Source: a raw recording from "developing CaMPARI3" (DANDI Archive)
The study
CaMPARI is a fluorescent calcium sensor that violet light converts permanently from green to red while calcium is high. Its fluorescence also dims reversibly on binding calcium, the opposite sign to GCaMP. To develop CaMPARI3, the authors expressed CaMPARI1 and candidate variants in mice with viral vectors and compared them by two-photon imaging of living visual cortex.

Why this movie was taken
It is one of many recordings in that comparison. Mouse phpV8-4 (about P60, sex not recorded) received CaMPARI1 variant 8 by retro-orbital injection of a PHP.N-capsid virus. Imaging was at 950 nm, 120 µm deep by the recording's name, during visual stimulation of unstored type and timing. Left: fluorescence. Right: same area, with the fall below each pixel's 85th percentile in this clip, in noise units, shown as white. The clip runs 0-59.6 s, the start of a longer recording, in 150 frames of 12 averaged raw frames (about 0.4 s each), smoothed in time and space. It is a 172x172 px crop of a 512x512 field, placed to include the clearest local dip in the authors' traces. No scale; no motion or bleaching correction. Faint flickering mottle is noise; movement, bleaching, stray light or vessel shadows can also show on the right.

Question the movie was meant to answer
Does this variant's fluorescence change during visual stimulation, and if so where and when?

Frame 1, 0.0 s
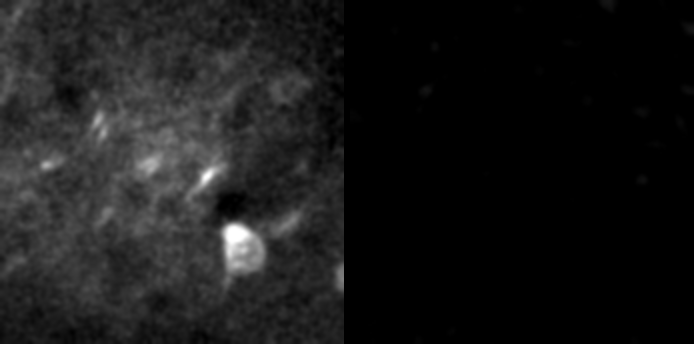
Neurons near the top of layer 2/3 (probably, given the 120 µm depth) carry CaMPARI1 variant 8 in a mesh of dendrites and axons, the neuropil. One strongly expressing cell body dominates, brightest at one pole, mottled inside and tapering into a thin process below. A fainter rounded profile up and to its right may be a second soma. The short bright streaks are probably dendrite segments crossing the focal plane, and the dark patch above the bright cell could be a vessel or an unlabelled cell.

In visual cortex, synaptic drive from a preferred stimulus makes a neuron spike; voltage-gated channels then admit calcium, which pumps and exchangers clear over hundreds of milliseconds to seconds. Calcium binding to the sensor's calmodulin dims this protein, so activity should appear as a transient fall in fluorescence, white in the dip map. The test is whether this variant dims measurably, and in which cells.

At present the map is almost empty, including over the bright soma, so the sensor there sits near its upper fluorescence level for this clip. That fits low resting calcium, though later bleaching would also make the opening frames look undimmed.

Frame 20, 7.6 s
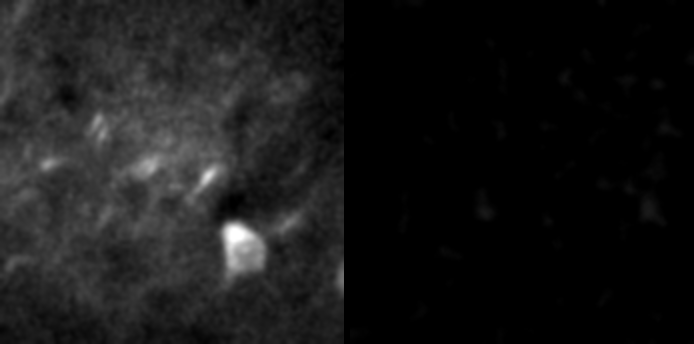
The strongly expressing neuron shows no sign of a calcium rise in these first 7.6 s: its soma keeps its brightness within a few per cent and stays blank in the dip map. Either it fired little, or its spikes moved too little calcium for this variant to report above noise. Stimulus times are not stored, so this silence cannot be called a failure to respond.

Faint smudges now lie in the neuropil among the dark round profiles and near the short process beside the soma. At the same moment the possible second soma loses about a quarter of its contrast and the short bright process fades by several per cent, so a brief tissue movement is more likely than local calcium entry.

The soma's interior now reads as a rounder, dimmer zone below a bright cap, probably the nucleus with less sensor beneath sensor-rich cytoplasm. The dark rounds ringed by neuropil are probably weakly expressing or unlabelled cell bodies, whose activity this sensor would not reveal.

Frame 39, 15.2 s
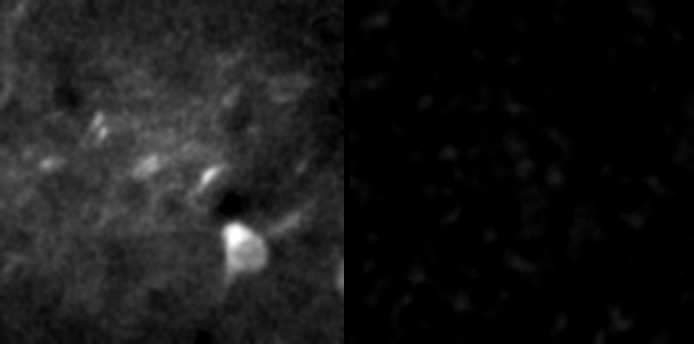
The bright neuron probably fired a burst of spikes in this interval, and its sensor reported the calcium. The dip map is almost blank over the soma at 8.8 s, shows a weak patch at 10.0 s, and fills across the cell body near 11.2 s. Fluorescence above background falls by about 13-15%, almost equally in the cap, the flank, the base and the probable nucleus, stays below half depth from about 10.4 to 12.8 s, and has nearly recovered by 14.0-15.2 s. In earlier work CaMPARI1 neurons in visual cortex dimmed by a median of about 10% to gratings [PMC9871923], so the size is reasonable. Temporal smoothing broadens the timing.

The soma keeps its outline, and the neuropil stays level within half a per cent from 10 to 14 s. That argues against a field-wide light change and makes movement unlikely; recovery rules out bleaching as the main cause. Both soma and neuropil do end about 5% below their level at 7 s, a slow fade from bleaching or drift.

Variant 8 therefore probably dims reversibly in this cell. Without stimulus times, a visual response cannot be separated from spontaneous firing. The smudges at 7.6 s had faded by 8.8 s, as the possible second soma regained its contrast, so they probably came from movement.

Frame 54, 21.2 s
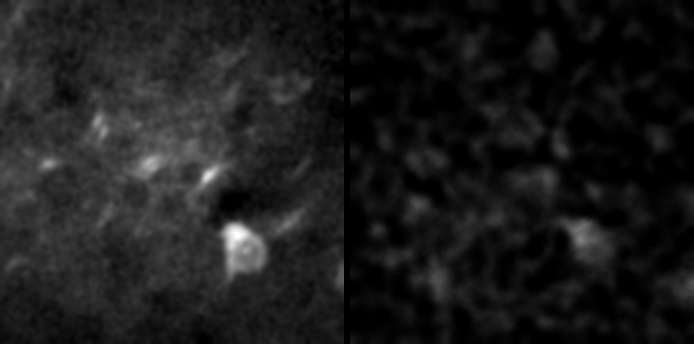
The bright neuron may be entering a second, weaker calcium rise, but this time the dimming is not confined to it. The dip map stays almost blank until 17.2 s, so the sensor had recovered from the earlier event. The neuropil then fades slowly, by about 7% of its signal from 17 to 21 s, with faint patches from about 18.4 s. The soma falls mainly after 20.0 s: over the next 1.2 s it loses a further 2-8%, nucleus and far side included, while the neuropil loses about 1%. The process below the soma and the possible second soma dim too.

One reading is that many dendrites and axons took up calcium as local network activity rose, bringing this cell along. A change in imaging depth or in blood volume could also dim the field; in other mice, gratings dimmed even calcium-insensitive GFP in visual cortex through blood-vessel changes [PMC12119086]. The nucleus now shows a clear bright centre, but the second soma stays as sharp as before, so a focus shift is not established.

This dip is weaker evidence for variant 8 than the isolated one at 11 s. Whether the soma recovers independently of the neuropil will help decide.

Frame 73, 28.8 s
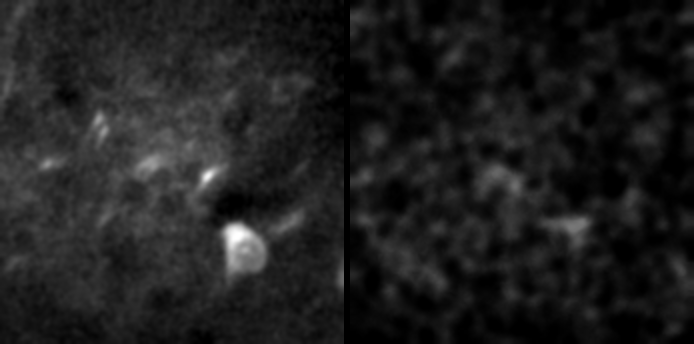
The bright neuron recovers on its own while the neuropil stays dim, which makes a small calcium rise near 21-22 s more likely than it looked. Its dimming is deepest at about 21.6 s and still covers the whole soma at 22.4 s, stays below half depth for about 2 s, and is almost gone by 24.4-24.8 s. Over that time the neuropil regains little of its earlier loss, so the soma's recovery cannot come from a return of light to the whole field. The possible second soma also recovers by 24.8 s, so tissue movement shared by these two cells is not excluded.

A smaller dip of a few per cent crosses the soma at 26.4-27.2 s with the neuropil nearly level. By 28.8 s only a band along the cap stands out, reaching past the cell's edge into the unlabelled dark patch. A signal that crosses the border is better explained by displacement: the cell has by now crept sideways by about 1.5% of its own width, to which a bright edge is especially sensitive.

The neuropil dims faintly again from 28 s and the possible second soma becomes less distinct, from a change in depth or blood volume or from diffuse synaptic activity. The 11 s event remains the better evidence for variant 8.

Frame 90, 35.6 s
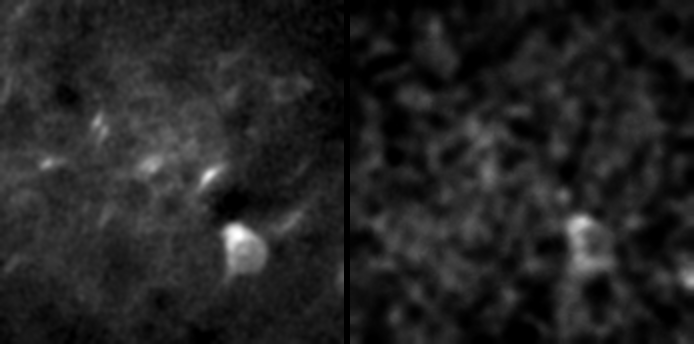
The bright neuron's sensor dims twice in this interval, each time across much of the cell, and the surrounding tissue dims less. A dip of about 4-11% spreads over the soma at 29.6-30.0 s and has largely reversed by 32.4-33.2 s. A stronger fall then starts at 34.4 s, and by 35.6 s the cytoplasm has lost roughly 8-15%, deepest at the base and flank, with the probable nucleus losing somewhat less. Calcium entry during spike bursts would produce such reversible, cell-wide dimming.

The surroundings join in unequally. By 35.6 s the neuropil has lost about 4% and the possible second soma about 8%, a bright structure at the crop's edge dims strongly, and the short and oblique processes barely change. A uniform loss of light would dim them all by the same fraction, so shared network activity, a change in depth, or uneven shading by blood vessels fits better. None of these can be singled out here, and the 11 s event, with its quiet surroundings, remains more convincing.

Between dips the soma sits about 7-13% below its opening level and the neuropil about 12% below, so slow bleaching or depth drift underlies these reversible changes.

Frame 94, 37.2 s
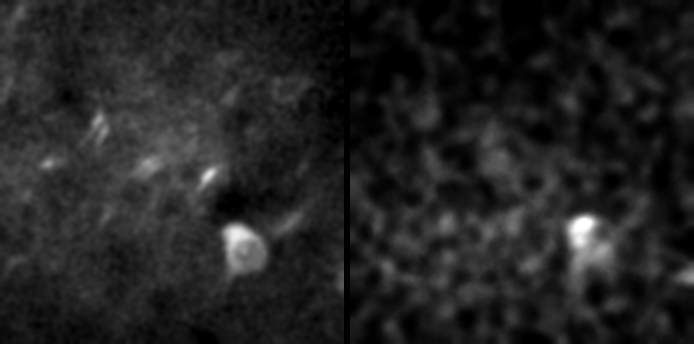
The bright neuron now dims about as much as it did near 11 s, which makes a second calcium rise likely. At 36.8 s its fluorescence is some 12-16% below its level three seconds earlier in cap, flank, far side and probable nucleus, and the thin process below dims still more. Calcium entering during a spike burst would be expected in both soma and proximal dendrite, if that process is one. By 37.2 s the lower soma and process have begun to recover while the cap stays strongly dimmed.

Unlike at 11 s, the tissue around it dims too: the neuropil is at its lowest near 36.4 s, about 5% below its earlier level, and the possible second soma dims with the neuron. The neighbouring oblique process dims slightly at 36.0-36.8 s and eases by 37.2 s; whether it belongs to this cell is unclear. A change in depth or blood volume probably contributes, or other cells are active together. Somata usually change little with depth shifts of a few micrometres [PMC7318612], so depth alone is an uneasy fit for a fall this large. Nor does nuclear detail point to one focal plane: the bright centre seen at 21.2 s is now at its faintest.

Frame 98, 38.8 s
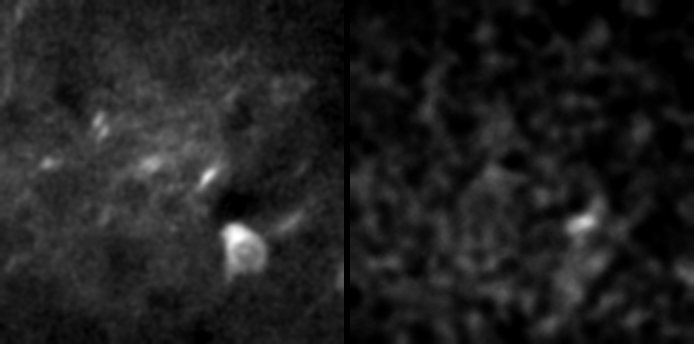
The bright neuron's sensor recovers over this interval, consistent with calcium being pumped out after a burst. The cap regains about half of its loss between 37.2 and 38.8 s, and the probable nucleus and the far side recover in step with it, while the base and lower process lag. The whole soma stayed below half depth for about 2.4 s, from 35.6 to 38.0 s, the same duration as the 11 s event.

Part of what remains looks like displacement. The strong dip at the cap shrinks to a narrow band along its outer edge, and from 38.4 s that band sends a tail past the cell into the margin of the unlabelled dark patch, where little sensor should be present, much like the band at 28.8 s. The cell has meanwhile shifted very slightly away from the dark patch, which would expose that edge.

The neuropil brightens by only about 1% while the soma regains much more, so most of the soma's recovery is its own. The 35-38 s episode therefore probably contains real calcium entry with movement added, although the wider dimming around 36 s keeps it less clean than the 11 s event.

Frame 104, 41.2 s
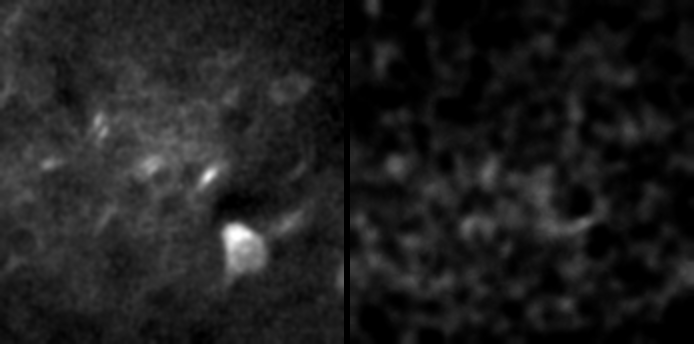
The bright neuron's sensor returns to about the level it had before the 35-38 s episode, so any calcium load has been cleared. The recovery is uneven: it pauses around 39.2-40.4 s and then completes in the cap and the probable nucleus, while the flank and base stay a little dimmer. By 41.2 s the dip map shows only a thin arc over the cap's edge, so the loss was reversible rather than bleaching.

The arc runs past the cell along the rim of the unlabelled dark patch, whose outline has also shifted. Slight displacement explains this better than calcium; if the patch is a vessel, a small change in its calibre could contribute.

Over the same interval the bright centre of the probable nucleus becomes clearer, and the possible second soma shows as a faint ring, which supports its being a cell. The imaging plane may therefore have moved a little, but the neuropil stays nearly level while the soma brightens, so calcium clearance remains a reasonable explanation for the soma-wide part of the recovery. The 11 s event remains the best evidence for variant 8, because its surroundings were quiet.

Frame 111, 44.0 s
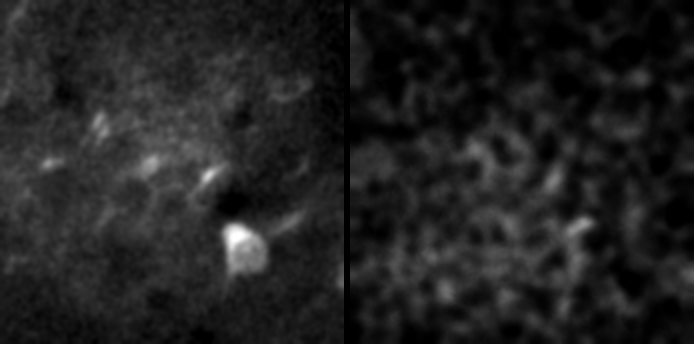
The bright neuron shows no new calcium event in this interval. The arc over its cap breaks up by about 42 s and is replaced by a weak dip along the cap's corner and the adjoining flank, which persists at similar strength to 44.0 s while most of the soma stays near blank. Calcium from a spike burst should spread through the cytoplasm and then decline, so the cell's slow sideways creep, now close to 2% of its width, explains this margin better.

The surrounding structures support that reading. The short bright process near the soma is fainter and now trails into a curved outline, with a narrow dip along its side. Rims of neuropil around dark, probably unlabelled cell bodies become clearer, the oblique process beside the soma looks thinner, and the possible second soma is again a partial ring. Neuropil dimming remains a faint mottle near noise.

This quiet stretch adds no evidence for variant 8. The soma holds nearly the level it had between earlier dips, but that is several per cent below the level of the first seconds, so some slow fading from bleaching or depth drift has occurred.

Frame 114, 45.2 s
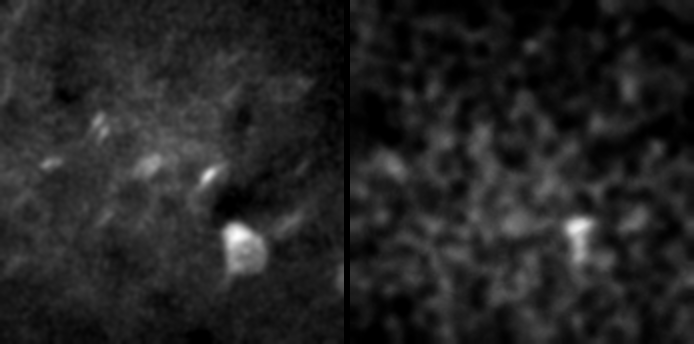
The bright neuron dims modestly across its whole body from 44.0 to 45.2 s, so a small calcium rise is possible, but much of the tissue dims with it. The fall is roughly 4-7% of fluorescence in the cap, flank and base and in the probable nucleus, and only about 1% on the far side. It looks limited to the cap and flank because those are the brightest parts and because the cell has crept sideways, which lowers one margin and raises the other.

The surroundings change at the same time. The neuropil loses about 2%, the oblique process and possible second soma lose more than the neuron does, and the second soma loses its ring. The neuron's own profile also blurs slightly, as it did not at 11 or 37 s. An elongated dark band opens between the soma and the oblique process, which could be a vessel widening or a new imaging depth.

A change in depth or blood volume is therefore at least as likely as spikes here, and cells active together are not excluded. The 11 s event remains the better evidence for variant 8.

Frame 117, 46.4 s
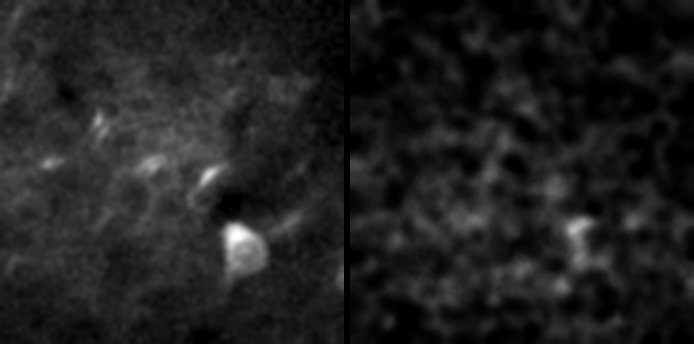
The bright neuron begins to recover, but only in part. Its cap regains a few per cent between 45.2 and 46.4 s and the probable nucleus about as little, while the flank and base stay dim, so in the dip map the signal runs down the flank to the base at 45.6-46.0 s before easing. Calcium clearance would brighten the whole cell, and a small return of the tissue would brighten its margins unequally, so the mixed pattern fits some of each.

Nearby structures shift over the same second. The curved outline trailing from the short process, seen at 44.0 s, returns, the unlabelled dark patch becomes more compact, and rims of neuropil around dark cell bodies sharpen. So quick a reversal makes the vessel widening suggested at 45.2 s less likely than a small displacement, since vessel calibre usually changes over seconds. The possible second soma and the neuropil brighten too, so the recovery is shared by the tissue, as the dimming was. This episode adds little evidence for variant 8.

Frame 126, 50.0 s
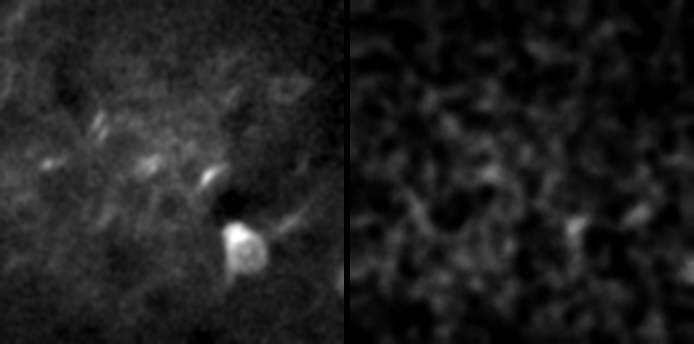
The bright neuron completes its recovery and shows no new calcium event, so it was probably quiet or firing too little for variant 8 to report. The dip over the cap and flank weakens steadily after 46.4 s, and the base, flank and probable nucleus all regain several per cent by about 49 s. From 48.8 to 50.0 s only the cap's corner stays weakly dimmed.

That corner has been dimmed to some degree since about 42 s, much longer than the 11 s event lasted. The cell has by now crept sideways by about 2% of its own width, away from that corner, and the whole field has faded slowly, so a lasting offset in position and slight bleaching explain the corner better than calcium.

The possible second soma forms a clearer ring from 48.0 s, as expected of sensor-bearing cytoplasm around a nucleus, while the outline trailing from the short process fades. This fits a change of imaging depth. Weak dips on the oblique process and at the crop's edge near 50 s barely exceed the neuropil's noise.

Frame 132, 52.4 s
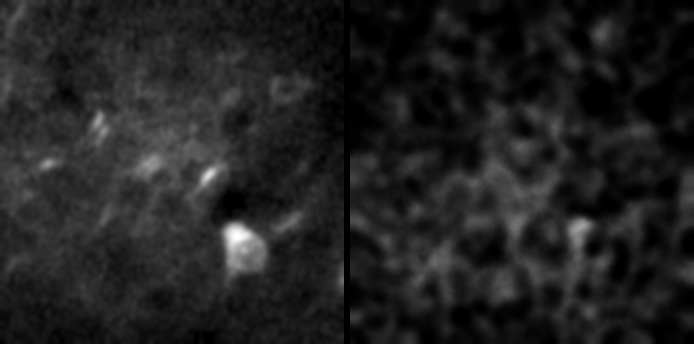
The bright neuron stays at its recovered level until about 51.6 s and then starts to dim across its whole body. By 52.4 s the cap and probable nucleus have lost about 4% of their fluorescence and the flank, base and far side about 6-7%. In the dip map this shows mainly as a stronger cap corner and a returning trail down the flank, because those parts are brightest and have already been lowered by the cell's sideways creep.

The neuropil is quietest near 51.2-51.6 s, then dims by about 2% in a mesh around the dark, probably unlabelled cell bodies. Diffuse synaptic calcium could produce that pattern, because the mesh is where the sensor lies, and the neuron might be receiving the same drive. However, the detail of the probable nucleus softens, the neuron's profile blurs slightly, and the possible second soma looks fainter by 52.4 s, so a focus shift is at least as likely. The change is small and shared with the tissue, so it adds no clear evidence for variant 8.

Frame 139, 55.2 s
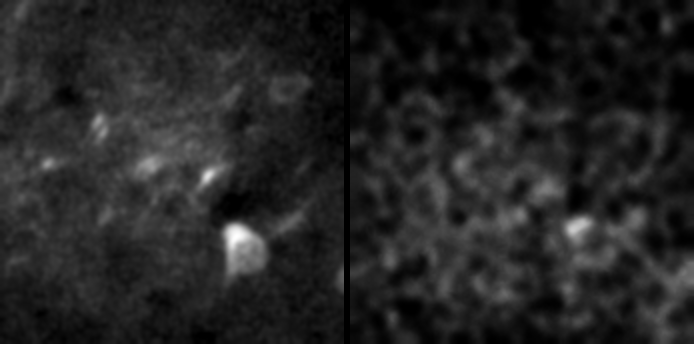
The bright neuron shows no convincing calcium event of its own, but it dims, partly recovers and dims again with the tissue. The fall that began near 52 s is deepest at about 52.8-53.2 s, eases by 54.0-54.4 s, and resumes by 55.2 s, when the probable nucleus and the far side have each lost about 5-6% and the cap rather less. The dip map shows this chiefly at the cap, with a trail down the flank at 52.8-53.6 s and faint patches in the lower soma at 55.2 s. The neuropil dims by 1-2% again from 54 s, so activity spread across the network, a change in blood volume and a shift in depth all remain possible.

The short process near the soma supports some movement: it thins at 53.2-53.6 s as an elongated dip appears beside it, then regains a trailing outline as that dip becomes a compact spot. Local dendritic calcium is possible, but the changing shape favours movement. The possible second soma is sharpest near 54.4 s, and the oblique process stays weakly dimmed from about 53 s. The 11 s event remains the best evidence for variant 8.

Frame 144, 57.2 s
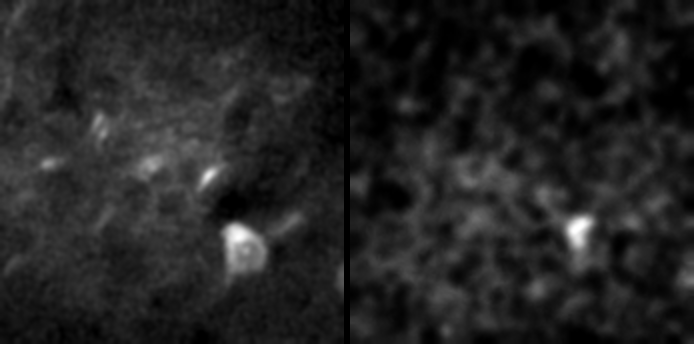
The bright neuron dims across its cap, flank and probable nucleus until about 56.4 s and then begins to recover, so a modest calcium rise is possible. Since 54 s the cap has lost about 7% and the nucleus 8-10%. The far side and base dip slightly earlier, near 55.2-55.6 s. In the dip map the signal is strongest over the cap, runs down the flank by 56.0-56.4 s with a faint trace toward the thin process, and retreats by 57.2 s. The dip map weights bright cytoplasm most, so the cap stands out more than the fractional change warrants.

The tissue dims as well: the neuropil loses about 3%, lowest near 55.6 s, and the possible second soma and the bright structure at the crop's edge lose more. The nuclear centre sharpens and the second soma's ring weakens, which suggests a depth change. That pairing is not a rule, however: at 37.2 s the soma dimmed more strongly while the nuclear centre was faint. A dark rounded profile between the second soma and the short process also becomes clearer.

Calcium, movement and blood-volume change cannot be separated here, so this adds only weak evidence for variant 8.

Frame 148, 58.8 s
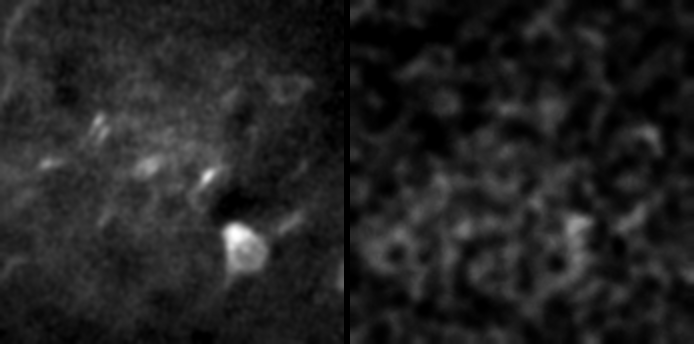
The bright neuron regains most of its fluorescence over about 1.6-2 s, quick enough for calcium clearance. The recovery covers the cap, the base and the probable nucleus, which each brighten by about 5-6% from 57.2 to 58.8 s; the flank lags. In the dip map this leaves a weak remnant at the cap and a faint trail along the flank that strays past the base into neuropil, where this cell's calcium should not reach, so displacement adds to the pattern.

The neuropil brightens by only about 1%, so the soma's recovery is larger than that of the tissue around it. As the neuron brightens, the possible second soma regains its ring and the short process regains its trailing outline. A return to another imaging depth could therefore also account for much of the change. Bleaching cannot, because the loss was reversible. The oblique process dims weakly from 58.4 s, barely above the neuropil's mottle.

So far, the best evidence for variant 8 remains the reversible, soma-wide dip near 11 s, with a second dip of similar size near 37 s that was shared in part by the tissue. The link of either to the visual stimulus cannot be tested here.

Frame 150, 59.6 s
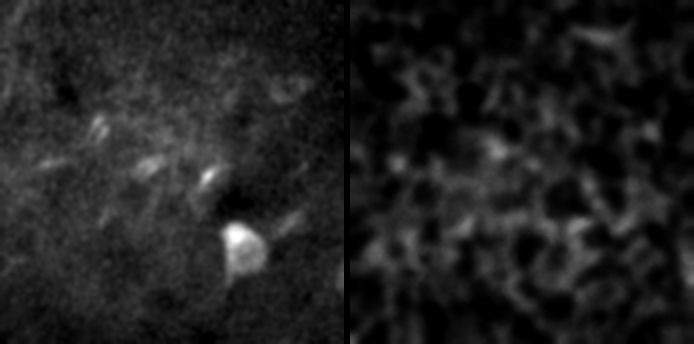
The bright neuron ends the clip without another calcium event. The dip left at its cap fades a little further in the dip map from 58.8 to 59.6 s, and the soma holds steady. Its fluorescence is nevertheless about 9-15% below the level of the first seconds, and the neuropil's signal is about 15% below, although most of that loss came before 36 s. Slow bleaching, a drift in imaging depth, or both must account for this, because the reversible dips had by then recovered.

In the neuropil, small dips appear at 59.6 s on a short process at the far side of the field, which looks fainter, and beside another bright process near the centre. Local calcium entry is possible, but the dips are barely stronger than the mottle, and the clip stops before any recovery could be seen.

Overall, variant 8 probably dimmed reversibly in one neuron near 11 s, and likely again near 37 s with movement or tissue-wide change added. Smaller soma-wide dips near 22, 30, 45 and 56 s were shared with the tissue and stay ambiguous. Whether any of this was driven by the visual stimulus needs the stimulus times and more cells.

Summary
Spikes admit calcium through voltage-gated channels. Calcium binding dims CaMPARI, and the sensor recovers as pumps and exchangers clear the calcium. Here one neuron expresses variant 8 strongly, amid sensor-bearing neuropil and dark, probably weakly expressing cell bodies.

The neuron showed no clear calcium rise before 8.8 s. It then probably fired a burst: its sensor dimmed from about 10 s, by 13-15% across the whole soma near 11.2 s, and recovered by 14.0-15.2 s while the neuropil stayed level. A fall of similar size and duration followed at 35-38 s, in the soma, probable nucleus and process below, but the neuropil dimmed by about 5% and other structures dimmed too, so calcium was probably mixed with movement or a tissue-wide change. Smaller soma-wide dips near 21.6, 29.6, 45.2, 52.8 and 56.4 s, mostly of about 4-10%, were also reversible and shared with the tissue. Beneath them the cell crept sideways by about 2% of its width, leaving a lasting dim margin at its cap. By 59.6 s the soma was 9-15% below its opening level and the neuropil about 15% below, from bleaching, depth drift or both.

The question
The movie answers partly. Variant 8 probably does change: it dimmed across the soma of one strongly expressing neuron, beginning near 10.0 s, deepest near 11.2 s, below half depth for about 2.4 s and nearly recovered by 14.0-15.2 s. The nearly equal fall in all parts of the cell, the stable outline and the level neuropil support calcium over movement. The size fits earlier work, in which CaMPARI1 neurons in visual cortex dimmed by a median of about 10% to gratings [PMC9871923]. The 35.6-37.2 s frames probably show a second response, less securely because the tissue dimmed as well. The border-crossing bands at 28.8 and 38.8 s are better explained by displacement, and the smaller dips stay ambiguous. Without stimulus times, none of this can be tied to vision, and one cell, chosen for its clear dip, cannot establish the variant's sensitivity.

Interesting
First, the probable nucleus shows a bright centre (21.2, 57.2 s) and dims by about the same fraction as the cytoplasm at 11 and 37 s. Sensor may have entered the nucleus and followed nuclear calcium; with GCaMP, nuclear accumulation accompanies overexpression and damage [PMC5904127]. Out-of-focus cytoplasm could look similar. Confidence is low. A z-stack with a nuclear marker, and firing compared between dim and bright cells, would test it.

Second, the neuron's dips recur every 7-11 s. A series of stimuli, slow changes in brain state or repeated tissue movement could set that pace, and the spacing is too irregular to choose. The sharpness of the nucleus does not follow the dips, so one revisited focal plane does not explain them all. Confidence in the recurrence is fair, in its cause low. Stimulus times, behaviour and the rest of the recording would test it.

Third, neuropil dimmed alongside the soma in every clear dip after the first. Shared network activity could do this, but so could blood: in other mice, gratings dimmed even calcium-insensitive GFP in visual cortex [PMC12119086]. Confidence is low. A calcium-insensitive second fluorophore, vessel dye and motion correction in depth could separate these.

